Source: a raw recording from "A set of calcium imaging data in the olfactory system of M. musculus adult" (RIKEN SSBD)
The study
In vivo two-photon GCaMP imaging of sensory neuron cell bodies, their axon terminals in glomeruli, and mitral/tufted cells, comparing activity during nasal airflow and during odors at several dilutions.

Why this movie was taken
It is one of a series of odor trials, here acetophenone 1:100 (dilution inferred from the file name), in a living, tracheotomized mouse with artificial sniffing, one cycle per 0.6 s (inferred). GCaMP3 is in mitral/tufted cells (dendrites in glomeruli, inferred). Both panels show the same 509 x 509 µm field, 1.99 µm per pixel. Left: fluorescence in gray. Right: dF/F against the mean of 48-53 s, 4 µm blur: black no change, red +30%, yellow +80%, white +150% or more, blue -25%, cyan -50%. There are 88 frames, 0.429 s apart (3-frame running mean), covering 39.9 to 77.3 s of an 81 s recording. Stimulus times are not recorded; odor onset at about 55 s is inferred from sampled trials of the series, and its end is unknown. There is no motion or bleaching correction. Single sniffs are not resolved; fast flicker or banding may be aliasing. The recording was not chosen for its content and may be uneventful.

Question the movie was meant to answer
Does fluorescence change around the time of odor delivery, and if so where, when and in which direction?

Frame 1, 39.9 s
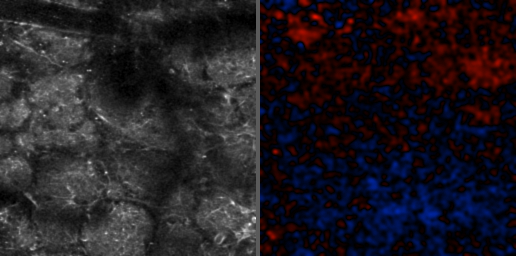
The apical dendrites of mitral and tufted cells, the output neurons of the olfactory bulb, fill the glomeruli here, visible as rounded patches of GCaMP3-labelled neuropil roughly 55-130 µm across. Thin bright processes run within and between them, probably dendrites, while the dark band across the top and the dark patch below it are probably blood vessels shadowing the tissue. In the mouse, sensory neurons expressing the same odorant receptor converge on the same few glomeruli, where they release glutamate onto these tufts. Local interneurons and inhibition from granule cells then shape the output, so an odor can raise calcium in some glomeruli and lower it in others. Airflow alone can also drive the circuit, partly because sensory neurons respond to mechanical stimulation. The trial asks which glomeruli acetophenone will recruit or suppress on top of that sniff-driven activity.

At 39.9 s, about 15 s before the inferred odor onset, the mitral/tufted cells appear to be in their resting, sniff-driven state. Calcium signals deviate only weakly, about 3% up on average in the upper field and 2-4% down in the lower field. This broad split cuts across glomeruli, so it is unlikely to be glomerulus-specific activity; sniff rhythm sampled during line scanning or a slow shift in resting level could produce it. A stronger patch over the upper-right glomerulus, near 9%, might be real spontaneous activity, but one frame cannot establish that.

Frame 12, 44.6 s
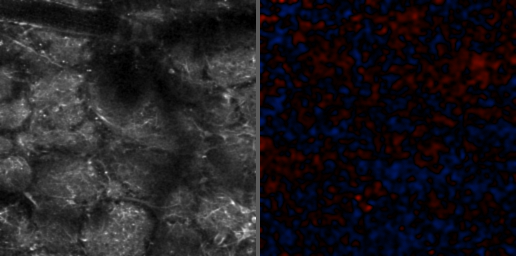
Before any odor is expected, mitral/tufted cells show weak, shifting activity, some of it organised by glomerulus. At 40.8 s calcium rises by about 7% across the large round glomerulus at the bottom of the field, filling its outline, and by a similar amount in a smaller glomerulus at the left edge. Both stay faintly raised until about 42.5 s; by 44.6 s the large one is back near baseline. Rises confined to single glomeruli suggest that sister cells share a brief excitatory input, probably from spontaneous or airflow-driven sensory neurons, and are coupled within the tuft. Sniff-locked activity could contribute.

The upper-right glomerulus stays raised by roughly 2-7%, patchily, which makes its earlier signal less likely to be a one-frame fluctuation; slow drift relative to the later baseline could still explain it. The upper field as a whole also stays 1-3% up until about 43 s without reversing, then fades. A sniff sampled at this frame rate should reverse within a second, so a slow change in resting activity or fluorescence fits this split better. Resting fluctuations like these are the background an odor response must exceed.

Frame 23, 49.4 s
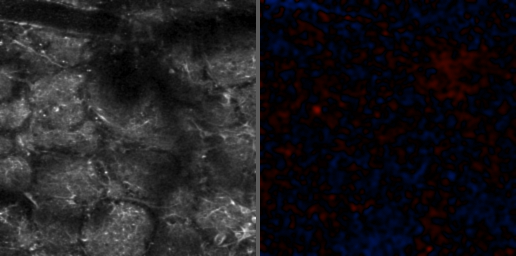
Before the expected odor, mitral/tufted cells show no sustained change, but weak calcium signals wax and wane with the sniff. The large bottom glomerulus is raised by about 2-3% at 46.8 and 48.5 s and lowered by as much at 47.6 and 49.4 s, while the upper-right area tends to do the reverse. Sampling a 0.6 s sniff every 0.429 s should produce an apparent cycle of about 1.5 s, and resting signals do cycle at that period. The phase also slides steadily from upper to lower tissue by about two thirds of a cycle, as expected when a frame is scanned line by line across most of one sniff. Frame averaging strongly damps this rhythm, so the real sniff-locked signal is larger than it looks. This makes a single spontaneous input less likely as the source of these later changes in the bottom glomerulus. The upper-right signal is also intermittent and now extends beyond that glomerulus into dim neighbouring tissue.

A small neuropil patch just above the bottom glomerulus brightens by about 7% at 45.1-45.5 s, fades by 46.3 s and brightens again at 48.1 s, perhaps from local tufted-cell or dendritic activity. Deviations look smaller from 48 s partly because the baseline begins there.

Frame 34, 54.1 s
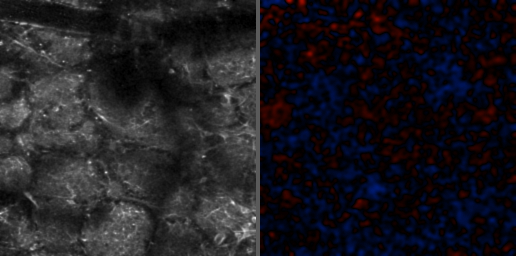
Mitral/tufted cells remain in their fluctuating, sniff-driven state, with no sustained or strong calcium change that would mark an odor response. Weak activity shifts between glomeruli, mostly within 3-8% of baseline. The centre-left glomerulus is lowered at 50.2 s and raised at 51.1 s, when dim neuropil beside the bottom glomerulus also rises. By 52.4 s calcium is mildly up in the left-hand glomeruli and down in that lower tissue, and by 53.2 s most of this has faded. These reversals fit aliased sniffing, perhaps with glomeruli responding at different phases.

The small patch above the bottom glomerulus behaves differently: it stays low at 51.1 s while its neighbours rise, is faintly raised at 52.4 s and is low again at 54.1 s. This strengthens the case for local activity there. A small soma-like body below the right-hand middle glomerulus rises by about 10% at 52.8-53.2 s, then falls back, as a brief bout of firing in one cell might do. The dim tissue beside the upper-right glomerulus falls about 3% below baseline by 53.2-54.1 s while the glomerulus itself is near baseline, arguing against sustained activity. The left-edge glomerulus is slightly raised at 54.1 s, still within the resting range. Signals along the upper vessel edge could be very slight movement.

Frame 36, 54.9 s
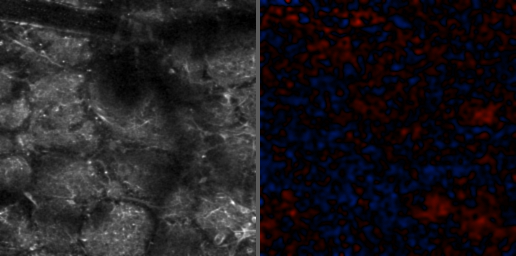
Mitral/tufted cells in a few right-hand glomeruli may be starting to respond, close to the inferred odor onset. By 54.9 s calcium is up in the small glomerulus to the right of the large bottom one and in the neighbouring bottom-right glomerulus, part of which was below baseline at 54.1 s. A third patch, in the glomerulus below the upper-right one, builds steadily from 54.1 s. The large bottom glomerulus stays near baseline, so the rise is selective.

Such a pattern would fit acetophenone reaching sensory neurons whose receptors bind it, with their glutamate depolarising the matching tufts. All three rises are still only about 4-8%, however, within the range of resting fluctuations, and the lower pair stands out in only one frame. Aliased sniffing remains possible, especially as a faint band of lowered signal crosses several glomeruli just above them. Frame averaging also blurs onset by about 0.4 s. Persistence beyond the 1.5 s apparent cycle would favour an odor response.

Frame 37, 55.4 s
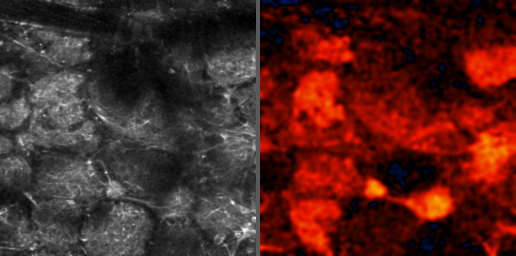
Mitral/tufted cells are now responding strongly across many glomeruli, almost certainly to acetophenone arriving near the inferred onset. Within one frame step, calcium rises by roughly 30% in the upper-right, upper-left and centre-left glomeruli and in the dim one left of the large bottom glomerulus. It reaches about 40% in the right-hand middle glomerulus and exceeds 50% in the small one to the right of the large one. Sensory neurons probably release glutamate onto these tufts, with feedforward excitation adding to it. The large bottom glomerulus rises by only about 7%, so its cells are either weakly driven or held back by inhibition. These sharp glomerular boundaries rule out drift or movement as the main cause.

The small patch above it rises with the small right-hand glomerulus, and a thin active process joins them. This suggests a tufted cell, or a tight cluster, sending its dendrite there. The bottom-right glomerulus continues its weak rise, from about 4% to 7%, so its cells may be receiving some odor drive too, although light from brighter neighbours could contribute.

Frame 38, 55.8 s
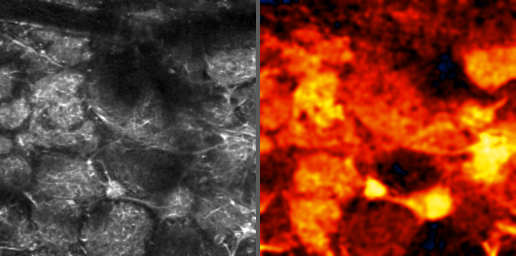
Mitral/tufted cells are still gaining calcium in nearly all the glomeruli recruited a frame earlier, with few newly joining. Calcium reaches about 90% above baseline in the right-hand middle glomerulus and in the small one beside the large bottom glomerulus, about 50-60% in the centre-left ones, and about 50-55% in the upper-right and lower-left ones. The small glomerulus above the right-hand middle one now joins clearly, with a thin active process leaving it. Within the centre-left glomerulus the same gaps stay low as its tufts intensify, so the same dendrites are probably gaining calcium.

The bright patch and its process climb with the small glomerulus they join. The patch is about 33 µm across and granular, too large for one tufted cell, whose soma is 10-20 µm wide (PMC11881907), so it is more likely a small lobe of neuropil or a cluster of cells. The large bottom glomerulus and the bottom-right one rise only to about 15%, so their weak drive persists. A milder rise across surrounding neuropil, about 34% in the large dim central glomerulus, may combine weaker recruitment with out-of-focus light. Frame averaging and slow GCaMP3 kinetics could stretch an abrupt onset into this ramp.

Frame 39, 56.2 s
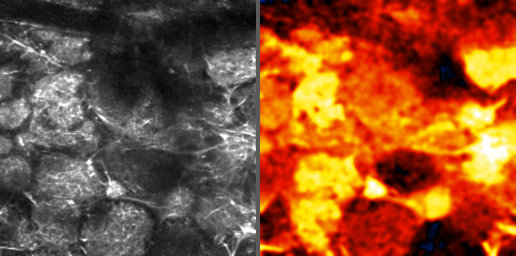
Acetophenone-driven calcium is still climbing in most recruited mitral/tufted cells, and the glomeruli now diverge in timing. Calcium passes 150% above baseline in parts of the right-hand middle glomerulus and nears it in the small one above, whose thin process also brightens. The upper-right, centre-left and lower-left tufts reach roughly 70-95%. Each frame averages three, so much of this three-frame climb is one abrupt onset spread over about 1.3 s; continued glutamate release and slow GCaMP3 decay need explain only the remainder. The bright upper-left dendrites lag behind, rising from 40% to 72%, and so seem to be recruited or to load with calcium later.

The small glomerulus beside the large bottom one, among the earliest strong responders, has levelled off at about 93%. With averaging, that means its underlying signal is already falling; receptor adaptation or growing inhibition could limit it, though sniff aliasing could produce a brief dip. The patch connected to it still brightens, perhaps because it holds calcium longer.

The large bottom glomerulus and the bottom-right one remain only weakly raised, near 20%, while the large dim central glomerulus reaches about 50%, partly perhaps from out-of-focus light. Dim tissue below the small glomerulus stays at baseline.

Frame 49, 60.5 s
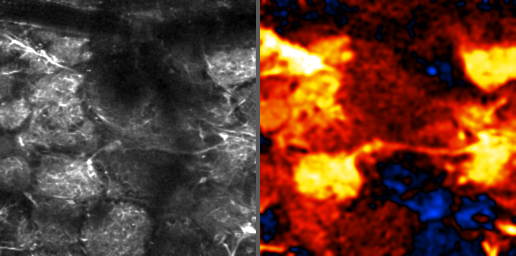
Mitral/tufted cells peak at about 56.7-57.1 s and then split into sustained and transient responders, and some fall into suppression. The small glomerulus beside the large bottom one collapses from about 93% to 15% above baseline by 57.1 s, drops below baseline by 58.4 s and stays there, near -15%. The patch and its process collapse with it, the patch slightly later, which strengthens the case that they are connected. The earlier levelling-off was therefore the start of shutdown, and the strong drive lasted only about a second.

Calcium also falls quickly in the lower-left glomerulus, and in the large dim central one from about 50% to 15%. The bottom-right glomerulus reverses sign, from about 20% above baseline at 56.2 s to 5-7% below, while dim tissue beside the large glomerulus dips slightly. Lateral inhibition through periglomerular, short-axon or granule cells probably silences even sniff-driven activity here, though adaptation or depolarisation block of sensory neurons could also end the drive.

The upper-right, right-hand middle and one centre-left glomerulus stay strongly active, and the upper-left dendrites hold at about 120%, so odor input evidently continues and bleaching cannot explain the losses. A soma-like body below the right-hand middle glomerulus peaks late, near 75% at 59 s.

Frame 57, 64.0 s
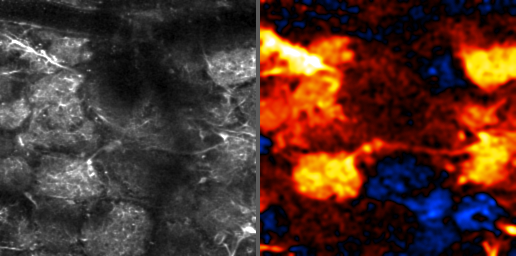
Mitral/tufted cells have settled into a slow decline, while suppression spreads around the active glomeruli. About 9 s after onset, the upper-right, right-hand middle and strongest centre-left glomeruli are still roughly 70-80% above baseline. The rapid collapse of the small glomerulus earlier shows that GCaMP3 here can fall within a second or so, so these cells are probably still being driven. The right-hand middle, both centre-left and the glomerulus above the right-hand middle one lose about a fifth to a quarter of their signal between 60.5 and 64.0 s, and the lower-left glomerulus falls to near baseline. The upper-right glomerulus and upper-left neuropil fade less, and the upper-left dendrites barely change. Adaptation or growing inhibition, differing by glomerulus, fits better than a sudden loss of odor. After a 30 s odor, related work traced weakened glomerular responses mainly to adaptation of sensory neurons (PMC4585128).

Calcium drops further in the bottom-right glomerulus, to about -14%, and across dim tissue beside the active centre-left one. This favours lateral inhibition, although fading out-of-focus light or adapted airflow input could add to it. A long thin process between the centre-left and right-hand middle glomeruli stays active but weakens by about half, and is probably a dendrite of a driven cell.

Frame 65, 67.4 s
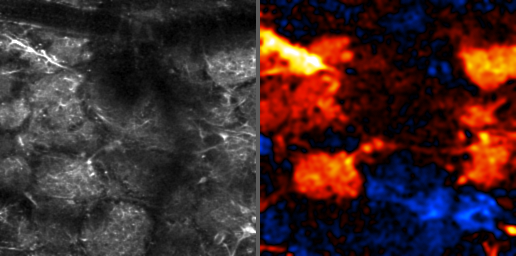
Mitral/tufted cells decline slowly until 67.0 s, then most lose calcium together, suggesting that acetophenone input is ending. By 67.4 s the strongest centre-left glomerulus falls from roughly 56% to 40% above baseline. The right-hand middle and upper-right glomeruli and the upper-left neuropil drop in the same frame step. Earlier losses differed between glomeruli, as expected of local adaptation or inhibition, whereas this shared fall fits sensory neurons withdrawing glutamate across most of the field. Odor offset near 67 s is therefore probable, though a sniff-aliased dip must be excluded by continued decay, and frame averaging blurs its start.

The small glomerulus above the right-hand middle one does the opposite, rising from about 29% to 36%. The upper-left dendrites stay brightest and fade least, perhaps because they hold more calcium or remain driven. The long process toward the right-hand middle glomerulus fades further, to about 10%.

Suppression in the bottom-right tissue does not lift, and the large bottom glomerulus and its surroundings now slip slightly below baseline. Inhibition may outlast excitation, but lost out-of-focus light could contribute. Only the small suppressed patch beside the upper-right glomerulus recovers, to baseline.

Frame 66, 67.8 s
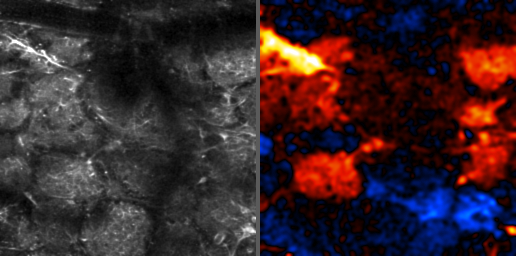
Mitral/tufted cells keep losing calcium for a second frame step, consistent with acetophenone input ending. The strongest centre-left glomerulus falls to roughly 28% above baseline across its whole outline, and the neuropil below the upper-left dendrites fades from about 36% to 26%. The upper-right and right-hand middle glomeruli also drop. Two steps still span less than one apparent 1.5 s sniff cycle, and frame averaging can turn a single abrupt fall into both, so they are not independent evidence and aliasing is not fully excluded.

The decline is not uniform. The small glomerulus above the right-hand middle one keeps rising, to about 41%, which slow calcium clearance cannot explain; its cells may be gaining drive or escaping inhibition as their neighbours fall. The bead-like swellings on the process leaving the centre-left glomerulus fade only slightly, and the upper-left dendrites barely change, so these compartments may clear calcium more slowly or still be driven.

Tissue between the left-hand active glomeruli now dips slightly below baseline, perhaps from lingering inhibition or lost out-of-focus light. Bottom-right suppression persists, while the small patch beside the upper-right glomerulus has passed slightly above baseline.

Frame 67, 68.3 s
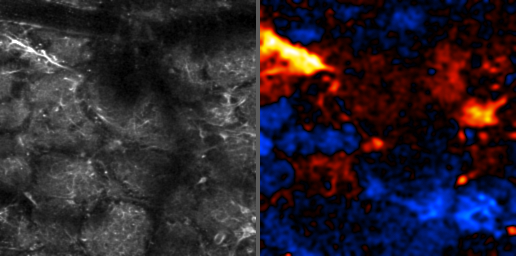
Most driven mitral/tufted cells now have lost nearly all their odor-evoked calcium, making the end of acetophenone input near 67 s very likely. The upper-right glomerulus collapses from 37% above baseline to about 7%, and the centre-left and right-hand middle glomeruli fall to about 5-7%. The three successive drops are probably one abrupt loss spread by frame averaging. This frame shares no raw samples with the one at 67.0 s, however, so the low level has lasted through three samples, and a sniff-aliased dip is now hard to defend. A fall this fast also shows that GCaMP3 was not simply holding the response up.

The small glomerulus above the right-hand middle one continues its rise to about 50%, process included. The previously suppressed patch beside the upper-right glomerulus climbs to about 16%. Release from lateral inhibition as their neighbours fall silent could produce both, though a late sensory response to odor removal is also possible.

Left-hand tissue between glomeruli and the left-edge glomerulus sink to about -11%, and bottom-right suppression persists, suggesting inhibition or adapted airflow drive outlasts the odor there. The upper-left dendrites remain high, as does the soma-like body below the right-hand middle glomerulus, while the bead-like swellings fade.

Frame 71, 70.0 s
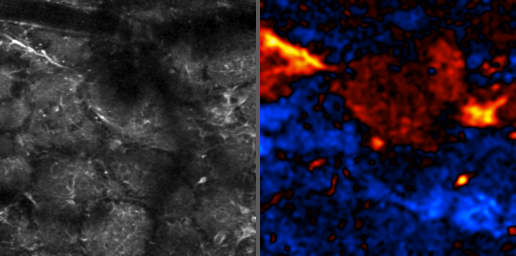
After acetophenone input ends, mitral/tufted cells split between undershoot and a delayed off-phase. The centre-left glomerulus passes below baseline, leaving only a few curved processes raised, which probably clear calcium more slowly or still fire. A shallow drop, deepest at the left edge (about -17%), joins the left-hand glomeruli to the suppressed bottom-right tissue (about -25%), consistent with lingering inhibition or adapted airflow input. The upper-left dendrites now decline, from over 100% to about 60-80% in their brightest parts.

Meanwhile, the large dim central glomerulus slowly rises from about 5% to 9% within a clear outline, having also responded at odor onset. The formerly suppressed patch beside the upper-right glomerulus reaches about 24% by 69.1 s, then eases. The soma-like body below the right-hand middle glomerulus, active since onset, climbs from about 43% to 71%, while the small glomerulus above stays high. In other mouse-bulb imaging, some juxtaglomerular neurons respond specifically to odor offset (PMC3578271). These rises outlast one apparent sniff cycle, which supports release from inhibition or rebound, but late sensory input remains possible; altered vessel shadowing could add to the central signal.

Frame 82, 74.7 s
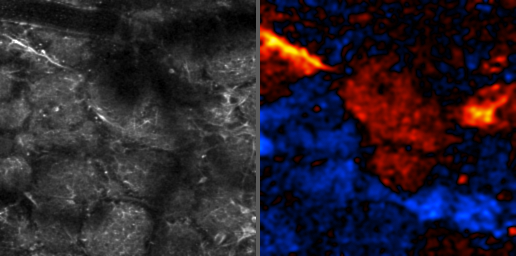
The off-phase in mitral/tufted cells is spreading and becoming sustained rather than ending as a brief rebound. The large dim central glomerulus climbs to roughly 14% above baseline by about 72.6 s, then holds. The glomerulus just below it starts slightly under baseline, begins to rise at 70.9 s and levels off at about 10%. Their staggered timing and the quiet gap between them favour two separately driven tufts over altered vessel shadowing. Release from lateral inhibition probably contributes, but a plateau this long could also reflect slow sensory input from residual odor.

Other off-responses end: the patch beside the upper-right glomerulus returns to near baseline by about 72.6 s. The soma-like body stays bright until 71.7 s, then falls sharply, suggesting that a bout of firing stopped.

The small right-hand glomerulus and the upper-left dendrites remain strongly raised, near 50%, the latter fading only slowly. As the curved processes in the centre-left glomerulus fade, its undershoot deepens to about -11%, while bottom-right suppression persists but begins to ease, from about -25% to -19%.

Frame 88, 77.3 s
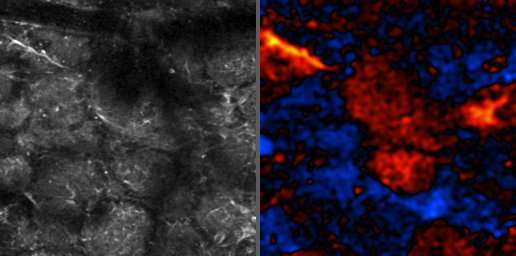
Mitral/tufted cells are still in transition about 10 s after the probable odor offset, with excitation and suppression both shifting between glomeruli. The lower of the two central glomeruli resumes rising, from about 10% to nearly 20% above baseline by 77.3 s, so its earlier levelling-off was only a pause. The large dim one above it holds, then eases slightly at the end. This divergence strengthens the case for separately driven tufts, through delayed disinhibition or residual sensory input. Dim tissue along the bottom edge, below the bottom-right glomeruli, also rises, to about 5-10%.

Suppression in the bottom-right glomerulus weakens further, from about -19% to -8%, whereas the small glomerulus beside it stays near -21%. The centre-left undershoot becomes slightly shallower and the left edge nears baseline. Bleaching would not reverse, so lingering inhibition or adapted airflow drive probably explains much of that loss. The upper-right glomerulus, near baseline before, dips slightly below it from about 76 s, perhaps a late undershoot or resting fluctuation.

The small right-hand glomerulus declines from about 48% to 35%, the soma-like body reaches baseline by 76.4 s, and the upper-left dendrites fade slowly.

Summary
Mitral and tufted cells receive glutamate from sensory neurons in glomeruli, while local interneurons shape their output. From 39.9 to about 54.5 s, their calcium fluctuated weakly, partly locked to the sniff: a 1.5 s apparent cycle, the one expected from sampling a 0.6 s sniff, slid in phase down the scan. A few right-hand glomeruli may have begun rising at 54.9 s; by 55.4 s many rose together, with some passing 80-150% by 56.2 s. Frame averaging makes this largely abrupt onset look like a ramp. Responses then diverged. The small glomerulus beside the large bottom one collapsed by 57.1 s and fell below baseline, and the bottom-right glomerulus reversed from about 20% above baseline to suppression. The upper-right, right-hand middle and centre-left glomeruli stayed active while slowly declining, probably through adaptation or growing inhibition. From 67.0 to 68.3 s most sustained responses collapsed, essentially as one abrupt loss, suggesting odor offset. The small glomerulus above the right-hand middle one instead rose from about 29% to 50% or more. Afterwards, the centre-left glomerulus undershot, two central glomeruli slowly rose to about 14-19%, and that small right-hand glomerulus and the upper-left dendrites stayed raised to 77.3 s. The circuit therefore kept reorganising after the main drive ended, probably through released inhibition, residual odor or both.

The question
The movie answers clearly that fluorescence changes, where, and in which direction, but only partly how this relates to odor timing. Near the inferred onset, calcium rises in many glomeruli (54.9-56.2 s), with sharp glomerular boundaries that movement or drift cannot explain. By 58.4-60.5 s, the small glomerulus beside the large bottom one and nearby tissue are below baseline. Most sustained signals fall at 67.0-68.3 s, and new rises appear in the central glomeruli through 77.3 s. Two repeat trials with the same odor show the same order of onset, collapse, offset and late rises, so the sequence follows the delivery rather than chance. Without recorded stimulus times, true latency and offset are unknown. Without an air-only control, odor specificity is not established. Resting fluorescence changed by only about 1% before the odor, so bleaching is a minor concern.

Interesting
1. The lower central glomerulus rises about 12% at onset, slips to about -6% by 67.0 s, then climbs to nearly 20% by 77.3 s. This could be release from inhibition or late sensory input. The late rise recurs in both repeat trials, but the dip below baseline is smaller in one and absent in the other, so I am confident of the rise and less of the suppression. Image sensory terminals and block GABA receptors locally.

2. The small glomerulus beside the large bottom one and the patch connected to it respond for about a second, then shut down while neighbours stay active. At about 33 µm the patch is too large for one tufted cell soma, so it may be a cluster or a small lobe of neuropil. This could signal odor onset. I am confident of the sequence, which repeats, but not whether inhibition, adaptation or depolarisation block ends it. Vary concentration and image terminals alongside the tuft.

3. A long process between the centre-left and right-hand middle glomeruli is active at 60.5 s, fades steadily to about 10% by 67.4 s and is lost by 68.3 s. Mouse mitral cells usually send one apical dendrite to one glomerulus, so this may be a tufted cell's lateral dendrite or another cell type. I am unsure; sparse labelling, a z-stack and patch recording would identify it.

